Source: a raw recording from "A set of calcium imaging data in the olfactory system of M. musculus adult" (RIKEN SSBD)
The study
In vivo two-photon GCaMP imaging of the adult mouse olfactory system, from sensory neurons to mitral/tufted cells, comparing activity during nasal airflow and during odors at several dilutions.

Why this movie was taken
It is one trial of a concentration series with benzaldehyde and valeraldehyde mixtures and blanks. The mouse is living and tracheotomized, with artificial sniffing, one cycle per 0.6 s (inferred). Odor: mixture containing benzaldehyde, 1:100 (from the file label; proportions unknown). GCaMP3 reports calcium in mitral/tufted cells (dendrites in glomeruli, inferred). Both panels show the same 509 x 24 µm strip, 0.66 µm per pixel. Top: fluorescence, fixed contrast, lightly smoothed. Bottom: dF/F against the mean of 48-53 s, 4 µm blur: black no change, red +30%, yellow +80%, white +150% or more, blue -25%, cyan -50%. 207 frames, 0.106 s apart, each the mean of 3 scans, cover 48.0-69.8 s of a 73 s recording. Stimulus times are not recorded; onset near 55 s is inferred from other trials' signals, and the end is unknown. No motion or bleaching correction, and detector offset is not subtracted, so tissue shifts can mimic dF/F changes and percentages are approximate.

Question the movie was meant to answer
Does fluorescence along this strip change during the odor trial and, if so, where, when and in which direction?

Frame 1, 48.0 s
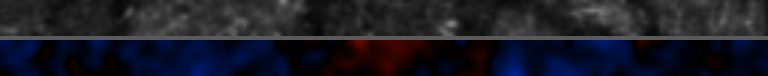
The strip crosses what is probably the glomerular layer of the olfactory bulb, where mitral and tufted cells spread their apical dendrites. Each glomerulus, in general, collects axons from sensory neurons carrying one odorant receptor. Their glutamate depolarizes the dendritic tufts, and calcium entering through voltage-gated channels and NMDA receptors brightens GCaMP3. Periglomerular and short-axon cells restrain this drive, so an odor can excite some glomeruli while suppressing others. Sensory neurons can also respond to airflow pressure itself, and artificial sniffing keeps that input arriving rhythmically without the animal's own breathing. The trial asks how a concentrated benzaldehyde mixture changes this ongoing activity.

At 48.0 s, probably some seven seconds before odor, the dendrites appear to be at rest or idling with the sniff cycle. Resting GCaMP3 fluorescence shows mottled patches with darker gaps, plausibly separate glomeruli and the tissue or vessels between them, though no boundary is certain. Calcium signal lies slightly below the baseline mean along much of the strip and modestly above it in a central stretch. That central stretch is dim, so noise or small tissue shifts could account for it as easily as spontaneous or sniff-driven activity; one frame cannot separate them.

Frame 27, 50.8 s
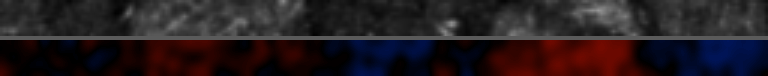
Mitral/tufted dendrites are not silent before the inferred odor onset: calcium in two broad patches rises and falls by roughly 5-10% several times. The more sharply bounded one, toward the far end beyond the dim central stretch, is above baseline at 48.4, 49.0 and 50.8 s and below it at 48.0, 49.4 and 49.8 s. These times fit a steady 0.6 s rhythm, the inferred artificial sniff, so airflow probably drives sensory neurons that excite these tufts on every cycle; where inhalation falls within the cycle is not recorded. The edges of the change match the patch's resting fluorescence, as expected if its dendrites share one glomerular input.

The tissue beyond this patch swings about 5% almost in antiphase, and the central stretch does so by only about 2%. Such order makes pure noise a less likely explanation of the first-frame signal. Lateral inhibition or a different sniff phase could produce this. The texture stays in place, but sniff-linked depth movement remains possible. No sustained response has appeared; this is the rhythm an odor response must exceed.

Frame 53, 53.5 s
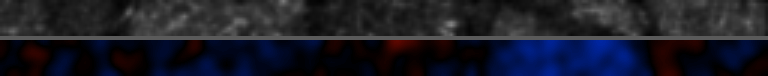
Mitral/tufted dendrites are still cycling around baseline rather than moving to a new calcium level, so no odor response is evident by 53.5 s. In the sharply bounded patch, calcium is high at 50.8, 52.6 and 53.1 s, low at 51.7 and 53.5 s, and near baseline at 51.2 and 52.1 s. Folded onto a 0.6 s cycle, these times line up with the earlier highs and lows, which supports the link to sniffing.

The broad bright patch on the other side of the central stretch rises most at 53.1 s but is already below baseline at 52.1 s; over the whole baseline it peaks about 0.05 s earlier in the sniff. The tissue beyond the sharp patch moves almost oppositely, perhaps through lateral inhibition or a different input phase.

A small bright structure beside the sharp patch brightens and dims with the two patches, its upper and lower parts tending to change together. Sideways displacement is too small to produce this, although sniff-linked depth movement could still contribute to these swings.

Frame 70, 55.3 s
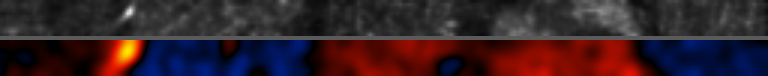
Mitral/tufted dendrites now break from the sniff rhythm, the first plausible sign of an odor response. The earliest and strongest change is local: a slender structure at the near edge of the broad patch rises to about +40% at 55.1 s and nearly +80% by 55.2-55.3 s, well beyond its earlier swings. It may be a dendrite or a small tufted cell body carrying a burst of spikes.

The sharply bounded patch keeps alternating on the 0.6 s cycle through about 55.1 s. At 55.2 s it fails to make its usual dip, and at 55.3 s, when it should be near -10%, it is at about +15-20%. The central stretch, at about +13%, rises with it instead of opposing it. Odor-driven sensory neurons probably add glutamate to these tufts at or between sniffs, close to the inferred onset.

The broad patch is about 7% below baseline, but similar troughs came earlier, so inhibition is not shown. Its texture and the small structure beside the sharp patch also look altered, so tissue movement may contribute; one frame cannot show persistence.

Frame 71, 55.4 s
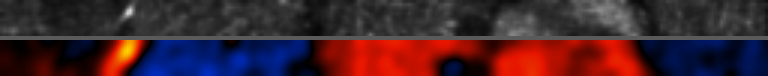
The mitral/tufted response is building rather than flickering. In 0.1 s, calcium climbs from about +13% to +25% in the central stretch and from about +17% to +24% in the sharply bounded patch, at a sniff phase when the sharp patch used to sit near baseline. GCaMP3 reports calcium with a lag, so this steady climb probably reflects odor-driven glutamate input that began slightly earlier and is still adding up in the tufts.

The dark gap between the two regions rises much less, with one small spot below baseline at its edge. This fits two separately driven dendritic territories, perhaps neighboring glomeruli, and argues against a uniform brightening of the tissue.

The slender structure holds near +75-80%, so its jump was not single-frame noise; its cell may keep firing, or calcium may simply be clearing slowly.

The broad patch falls to about -11%, lower than any of its pre-odor troughs and at a phase when it should be rising toward its sniff high. A brief suppression, perhaps by lateral inhibition or reduced input, is therefore more likely than an ordinary trough, though movement is not excluded. The tissue beyond the sharp patch stays within its earlier range.

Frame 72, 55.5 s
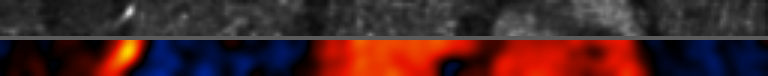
The central dendrites are still accumulating calcium, while those in the sharply bounded patch have leveled off. In 0.1 s the central stretch climbs from about +25% to +35-40% across much of its width, whereas the sharp patch stays near +25%. Odor-driven glutamate input is probably still growing in the central tufts. By earlier timing, the sharp patch is now near its usual sniff high of about +10%, so part of its level is ordinary ripple, while the central stretch used to oppose it and now far exceeds its own earlier swings.

The slender structure holds near +75-80% for another frame, consistent with continued firing or slow calcium clearance.

The broad patch recovers from about -11% to -5%, which argues against deepening inhibition. However, it is still about 10% below the level expected at this sniff phase, so mild suppression probably persists. The tissue beyond the sharp patch is close to its expected low, so it shows no clear effect.

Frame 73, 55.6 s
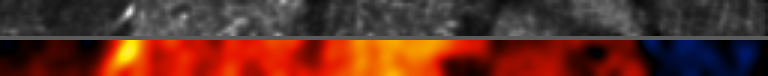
The odor response now recruits a third dendritic territory. In 0.1 s, the broad patch goes from slightly below baseline to about +30% across nearly its whole width, while the central stretch climbs to roughly +50%. Strong glutamate input probably reaches the broad patch's tufts later than its neighbors', as weaker receptor affinity or early inhibition could cause. Its mottled structures brighten largely in place, arguing against a sideways shift. Still, so abrupt and uniform a rise is fast for GCaMP3, so depth movement may contribute. This rise also makes the earlier suppression brief.

The sharply bounded patch falls from about +25% to +15%. Its usual sniff high has just passed, but the fall is about twice what the earlier ripple would give. Its excitation may be fading, or lateral inhibition from its active neighbors may be trimming it. The tissue beyond it dips again, within its earlier range, while the slender structure brightens further, to about +90%, consistent with firing.

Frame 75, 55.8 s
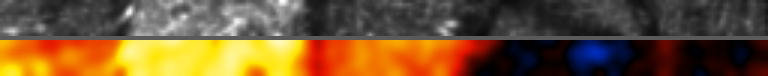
The odor response is now strongest in the broad patch, whose mitral/tufted dendrites go from about +30% to +80% and then roughly +100% or more in 0.2 s. The climb is steepest in the first 0.1 s, suggesting that tufts joined by shared sensory input, and in general by dendritic glutamate spillover and electrical coupling, are recruited together. Their texture brightens in place within sharp edges over successive frames, so depth movement is now a less likely main cause than I suggested.

A fourth territory, at the near end beyond the slender structure, follows about 0.1 s later, reaching roughly +50-60% from near baseline. Weaker or later receptor input could explain the delay. The slender structure can no longer be separated from its bright neighbor.

The central stretch levels off near +50%, perhaps as calcium entry and clearance balance. The sharp patch falls to baseline, with a spot slightly below it; lateral inhibition is possible, but its usual sniff trough is due.

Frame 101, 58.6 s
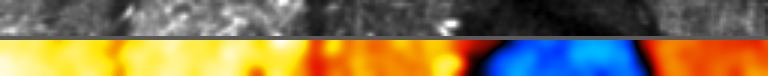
The odor now splits the mitral/tufted population: most territories stay excited while the sharply bounded patch is suppressed. Its dendrites fall about 25% below baseline by 56.3 s, then deepen slowly to an average near -34% (about -43% in places), and their roughly 10% sniff ripple all but vanishes. The patch has therefore lost its airflow-linked activity, not merely dipped. Its fine texture dims in place and nearby texture holds still, making movement an unlikely main cause. Interneurons driven by active neighbors may curb these tufts or their sensory terminals, or the sensory neurons may have stopped delivering input. In other mice, suppressed mitral/tufted calcium nearly always came with reduced glutamate input (PMC8059884).

The tissue beyond becomes a fifth excited territory, reaching about +50% at 57.2 s, and the small structure beside the suppressed patch climbs to about +100%. The near-end and broad territories reach averages near +140% and fall to about +105% within every sniff; these dips are ripple, not adaptation. The central stretch swings between about +40% and +85%. It peaks first in each sniff, the near-end and broad patches about 0.1 s later and the tissue beyond later still, so sniff-by-sniff input reaches the territories in a fixed order.

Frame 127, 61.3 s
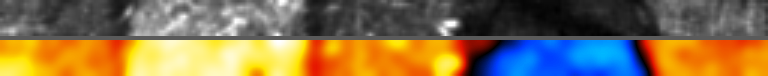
The near-end mitral/tufted territory is losing its excitation while its neighbors keep theirs, so the odor response is ending or adapting territory by territory. Until 60.7 s its calcium peaks on every sniff, at about +130-145%, with troughs near +90-105% between. The next peak, at 61.1 s, reaches only about +85-90%, and by 61.3 s the signal is at roughly +65% and falling. Its texture dims in place, arguing against movement.

The broad patch still makes a full sniff rise, to about +115-120% at 61.2 s, only slightly below its earlier peaks. The near-end loss is therefore not just a trough. Weaker or adapting receptor input, or growing inhibition of its sensory terminals, could cause it; falling odor concentration is also possible.

The central stretch (peaks up to about +94%) and the tissue beyond the suppressed patch (up to about +60%) also pulse on every sniff. The central stretch leads the near-end and broad patches by about 0.1 s and the tissue beyond trails them by a similar interval, so sniff-timed input reaches territories at different phases. The suppressed patch stays about a third below baseline with almost no sniff ripple, suggesting its loss of airflow-linked input persists.

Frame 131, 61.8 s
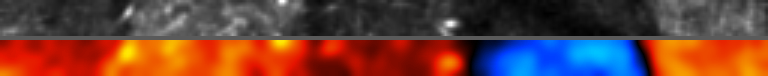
Excitatory drive to most mitral/tufted territories now appears to have collapsed, consistent with odor leaving the nose. Within 0.5 s, calcium in the broad patch falls steadily from about +115% to +45%, in the central stretch from about +60% to +20%, and at the near end from about +65% to +25-30%. At the same sniff phase, at 60.0 s, the central stretch was near a +90% peak, so this is not an ordinary trough. The broad patch's structures dim in place, arguing against movement. With so smooth a decline, calcium is probably being cleared faster than weakened sensory input replaces it. The near end's earlier loss may therefore have been the first sign of falling odor concentration, although simultaneous adaptation remains possible.

Not every territory follows: the tissue beyond the suppressed patch eases only from about +55% to +45-50%, perhaps because its receptors respond to lower concentrations. The suppressed patch stays about a third below baseline. Its suppression outlasts much of its neighbors' excitation, whether through lasting inhibition or because its tufts have not regained enough input to refill calcium.

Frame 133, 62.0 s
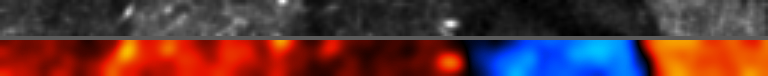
Calcium in the mitral/tufted tufts keeps draining, but more slowly, as expected when pumps and exchangers clear a falling excess that sensory input no longer renews. In 0.2 s the broad patch slips from about +45% to just under +30%, the near end from about +28% to +17%, and the central stretch from about +20% to +10%. No sniff-timed rebound interrupts the decline, though 0.2 s covers only a third of a cycle.

Compact structures lag behind their surroundings. The slender structure stays near +65%, and the small bright structure beside the suppressed patch slips only from about +44% to +38%. If these are cell bodies or thick dendrites, their smaller surface relative to volume would slow clearance; continued firing is also possible.

The tissue beyond the suppressed patch holds near +45-50%, so its drive probably persists independently. The suppressed patch remains about a third below baseline: its calcium has not recovered as its neighbors quiet, which suggests lasting inhibition or slow return of its own input.

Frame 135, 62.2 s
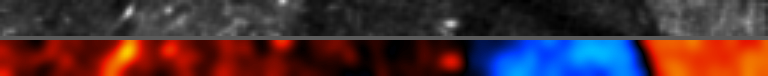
The broad patch's mitral/tufted dendrites have now missed a sniff: nearly a second has passed since their last peak and calcium has only fallen. Odor drive there has therefore lapsed for at least this cycle, though one missed rise cannot show that it has ended. In the last 0.2 s the signal goes from just under +30% to about +15%, with little left between the brighter structures. The central stretch is close to baseline without a clear undershoot, so rebound inhibition is not evident.

The compact structures part ways. The small one beside the suppressed patch fades to about +20%, as slow clearance predicts. The slender one dips to about +55% at 62.1 s, then returns to nearly +70%, so clearance alone no longer explains it; its cell may still be firing, though slight tissue movement could shift so thin a structure.

The tissue beyond the suppressed patch eases only slightly, to about +42%, while the suppressed patch stays about a third below baseline. Both therefore keep their opposite states after the other territories have largely relaxed.

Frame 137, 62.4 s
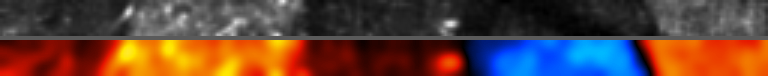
The broad patch's mitral/tufted dendrites fire up again, so the missed sniff did not mark the end of their drive. Calcium climbs from about +15% to +25% in 0.1 s and +55% by 62.4 s, in step with the sniff rhythm. The rise spans the patch, stops at its old edges and brightens its structures in place, so movement is an unlikely main cause.

The acceleration suggests a shared burst: residual sensory input, perhaps relayed by external tufted cells, may reach threshold and spread through dendritic glutamate and electrical coupling. In other recordings, mitral cells of one glomerulus can burst together this way, and not on every sniff.

The central stretch stays within 10% of baseline and the near end near +15%, so drive has not returned everywhere. The suppressed patch and excited tissue beyond it hold their opposite states, suggesting that each territory follows its own time course.

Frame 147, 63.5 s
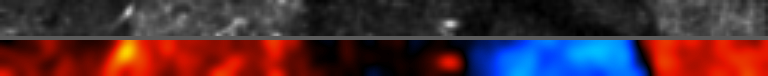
The renewed burst in the broad patch is brief: its mitral/tufted dendrites peak at about +75% at 62.5-62.6 s, fall to roughly +37% by 62.9 s and reach about +22% at 63.5 s. The shared drive therefore seems to have lasted less than one sniff, after which clearance again outpaced calcium entry. A small bump to about +44% at 63.1 s, roughly one sniff after the peak, suggests that the next airflow pulse recruits the tufts only weakly. The small structure beside the suppressed patch rises at the same time, however, so sniff-linked depth movement could contribute.

The slender structure stays elevated, near +70% at 63.5 s while its neighbor dims, so its cell probably has its own lasting drive. The central stretch settles at baseline, with only faint, shifting dips below it. The tissue beyond the suppressed patch eases from about +45% to +30%, yet the suppressed patch itself does not recover, so its suppression outlasts even this late burst.

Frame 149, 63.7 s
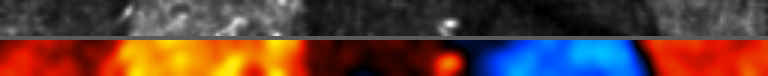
The broad patch's mitral/tufted dendrites fire a second late burst, so the 62.5 s burst was not the last. Calcium climbs from about +22% to +39% in 0.1 s and roughly +60% by 63.7 s, across the whole patch and within its old edges. This rise starts about 1.2 s after the previous one, or two sniff cycles, with only a weak bump between. Residual sensory input may thus trigger the shared burst on alternate sniffs, if inhibition or refractoriness blunts the intervening one; two bursts cannot establish that pattern.

The near end rises weakly, to about +20%, and the central stretch barely lifts. The small structure beside the suppressed patch reaches about +40% and its lower part brightens; sniff-linked movement or its own input could contribute there. The slender structure dims slightly as its neighbor brightens, consistent with separate drive. The suppressed patch and the excited tissue beyond hold steady, arguing against a strip-wide shift.

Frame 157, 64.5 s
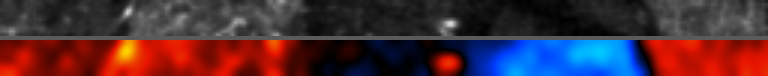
The broad patch's mitral/tufted dendrites end their second burst within about one sniff. Calcium holds near +60% until 63.8 s, drops to about +38% by 64.0 s and +28% by 64.1 s, and after a small rise eases to roughly +22%. That small rise, from +28% to +36% at 64.3 s, is all the next airflow pulse adds. The successive rises are now strong, weak, strong, weak, which fits bursting on alternate sniffs, though it is still only two cycles.

The near end and the tissue beyond the suppressed patch both dip around 64.0-64.1 s and recover by 64.3-64.4 s, roughly one sniff after their previous high. They probably still receive small airflow- or odor-linked inputs on each cycle. The small bright structure follows the same rhythm, so depth movement may contribute.

The slender structure is brighter at 64.0 and 64.5 s, when its neighbors are lower; separate drive or slight movement could explain this. The central stretch sits at baseline. The suppressed patch shows no ripple or recovery, so its inhibition or loss of input persists.

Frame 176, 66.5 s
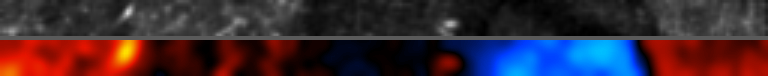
The broad patch's mitral/tufted dendrites are winding down, and airflow still modulates their calcium. It peaks at about +44% at 64.9 s, weaker than the two earlier bursts, reaches only +28% at 65.6 s, falls to about +11% at 65.9 s, recovers to +30% at 66.1 s and drops to roughly +7% at 66.5 s. Although the 65.6 and 66.1 s highs look alike, the rises leading to them differ: about 28 points, then 11, then 19. The larger rise still falls on every second sniff, so alternate-sniff recruitment survives while each pulse weakens and clearance lowers the troughs.

The small structure beside the suppressed patch dips at the same times, so depth movement may exaggerate this ripple. It does not explain everything: the near end, which had relaxed to about +15% soon after the main response, is slowly climbing again, swinging between about +18% and +36%. The slender structure reaches about +80% when its neighbor is low, consistent with separate, lasting drive.

Tissue beyond the suppressed patch eases from about +26-32% to +12-23%, probably as its own input wanes. The suppressed patch remains about a third below baseline, so even fading excitation around it has not yet brought recovery.

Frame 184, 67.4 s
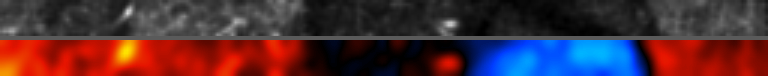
Airflow still recruits the broad patch's mitral/tufted dendrites, even though calcium clears almost completely between pulses. Calcium creeps from about +7% to +17% by 66.7 s, falls to roughly baseline at 67.0 s, its lowest since the odor response began, then climbs to about +23% by 67.4 s. The deep trough implies little sustained input remains. The 66.7 s rise of about 10 points falls between rises of about 19 and 21 points at 66.1 and 67.4 s, so the larger pulse still comes on alternate sniffs, as residual odor or refractory tufts might cause. The size of these pulses is nearing that of the patch's pre-odor ripple, so airflow alone may soon account for them.

Tissue movement may contribute: the slender structure shrinks and dims at 66.6 and 67.2-67.3 s, about one sniff apart, so its variations need not mean separate firing. The small structure and the tissue beyond the suppressed patch also dip near 67.0 s. The suppressed patch nevertheless stays about a third below baseline, so its loss of calcium outlasts these pulses.

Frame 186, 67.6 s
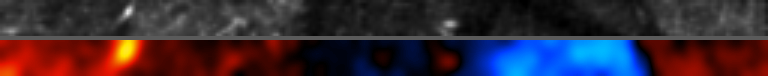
The broad patch's mitral/tufted dendrites finish this airflow-linked rise within about 0.2 s, calcium falling smoothly from about +23% to +9%, about one sniff after the 67.0 s trough. Each pulse now seems to add only a little calcium, which is removed before the next.

The near end eases from about +30% to +20%, and the tissue beyond the suppressed patch from about +20% to +12%, so this decline is shared by territories that followed separate courses during the odor. A common sniff cycle could synchronize them. However, the broad patch loses its excess proportionally faster than at 61.3-61.8 s, while the small structure dims and the slender one brightens to about +83%. Clearance alone is therefore unlikely; sniff-linked depth movement may contribute, as it may have to the similar ripple before odor.

The central stretch slips slightly below baseline, too little to establish inhibition. The suppressed patch remains about a third below baseline without ripple, so its lasting calcium loss is separate from this shared cycle.

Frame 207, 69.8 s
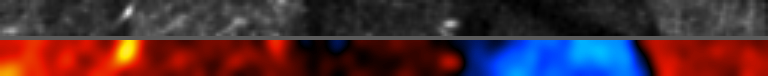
The broad patch's mitral/tufted dendrites have nearly relaxed, while the odor has left other territories in altered states. The broad patch now rises by a similar 12-15 points on every sniff, to about +17-18% at 67.9 and 68.5 s and +13% at 69.2 s, returns to baseline at 69.5 s and ends near +15%. The strong-weak alternation has therefore faded, and what remains is close in size and phase to the patch's pre-odor ripple, so ordinary airflow input may be enough to explain it.

The near end still swings between about +20% and +40%, and the tissue beyond the suppressed patch between about +12% and +26%, perhaps from residual odor or lasting excitability. The slender structure, now at about +70-95%, narrows at 67.9 and 69.1 s, as the near end brightens, so depth movement or an opposite sniff phase may add to the ripple.

The suppressed patch stays about a third below baseline, over 13 s after its fall, and still lacks its former ripple. Bleaching would hardly spare its neighbors, so lasting inhibition or lost ongoing input remains likelier; recovery is not seen.

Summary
In the olfactory bulb, sensory neurons excite mitral/tufted dendrites within glomeruli, while local interneurons can restrain them. Before odor, several territories rippled by 5-10% with the 0.6 s artificial sniff. A slender structure brightened first, at 55.1 s, then the central stretch and the sharply bounded patch by 55.3 s, while the broad patch dipped to about -11%. The broad patch was excited at 55.6 s, the near end by 55.7-55.8 s, and the tissue beyond the sharp patch after 55.9 s. The sharp patch meanwhile reversed, reaching about -25% by 56.3 s and then about -34% on average, and lost its sniff ripple. From 57 to 61 s the near end and broad patch averaged up to +135-145% at sniff peaks, pulsing every cycle; the central stretch led them by about 0.1 s and the tissue beyond lagged by a similar interval. The near end declined from about 61.1 s and the broad patch and central stretch from 61.3 s. The broad patch burst again at 62.5 and 63.7 s, with weaker rises on the sniffs between, then relaxed to pre-odor-like ripple. The near end fell to about +15%, then climbed slowly to about +30%. By 69.8 s the sharp patch was still low, while the near end, slender structure and tissue beyond were elevated.

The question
Yes: fluorescence changes strongly, in both directions and with different timing along the strip. Frames at 55.1-55.8 s show staggered excitation, 56.3-58.6 s suppression of the sharp patch, 61.1-62.2 s most territories declining, and 62.4-63.7 s late bursts. In the blank trial of the same strip, no territory shows a comparable response; only the central stretch rises, to under +20% at sniff peaks, and the ordinary ripple is present. The large changes are therefore odor responses rather than handling or bleaching. They are not specific to this mixture: valeraldehyde mixture at 1:100 gives a similar pattern. Neural activity is answered only partly, because calcium does not separate lost input from inhibition. Lateral movement is slight, but depth movement may add to the ripple. Percentages are approximate, and exact latencies need stimulus times.

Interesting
1. The sharp patch brightens to about +25%, then stays suppressed for over 13 s, although benzaldehyde mixture at 1:8100 excites the same patch to about +140%. Confidence in the sequence is high: its fine texture remains in place, so a lasting depth shift is unlikely. Confidence in the cause is low. Sensitive glomeruli elsewhere can respond less at high concentration, which has been explained by inhibition (PMC11908152), yet suppressed mitral/tufted calcium usually accompanies reduced glutamate input (PMC8059884); failure of strongly driven sensory neurons is also possible. Glutamate or sensory-terminal imaging with local GABA-receptor block would separate these.

2. The broad patch's late rises alternate strong and weak for about nine sniffs after 62.4 s, while the central stretch stays near baseline. Its tufts may need more than one sniff to recover. Confidence is moderate for the pattern here and low for the mechanism; the valeraldehyde 1:100 trial shows late rises with less clear alternation. Repeat trials with recorded odor concentration and mitral-cell recordings would test this.

3. The slender structure brightens at 55.1 s, half a second before its broad neighbor, and stays near +60-90% after odor. In the 1:8100 trial it is excited while the broad patch is suppressed, so separate drive, perhaps of a tufted cell, is moderately likely. Its sniff-linked narrowing may still reflect movement. Depth stacks and targeted recording would identify it.

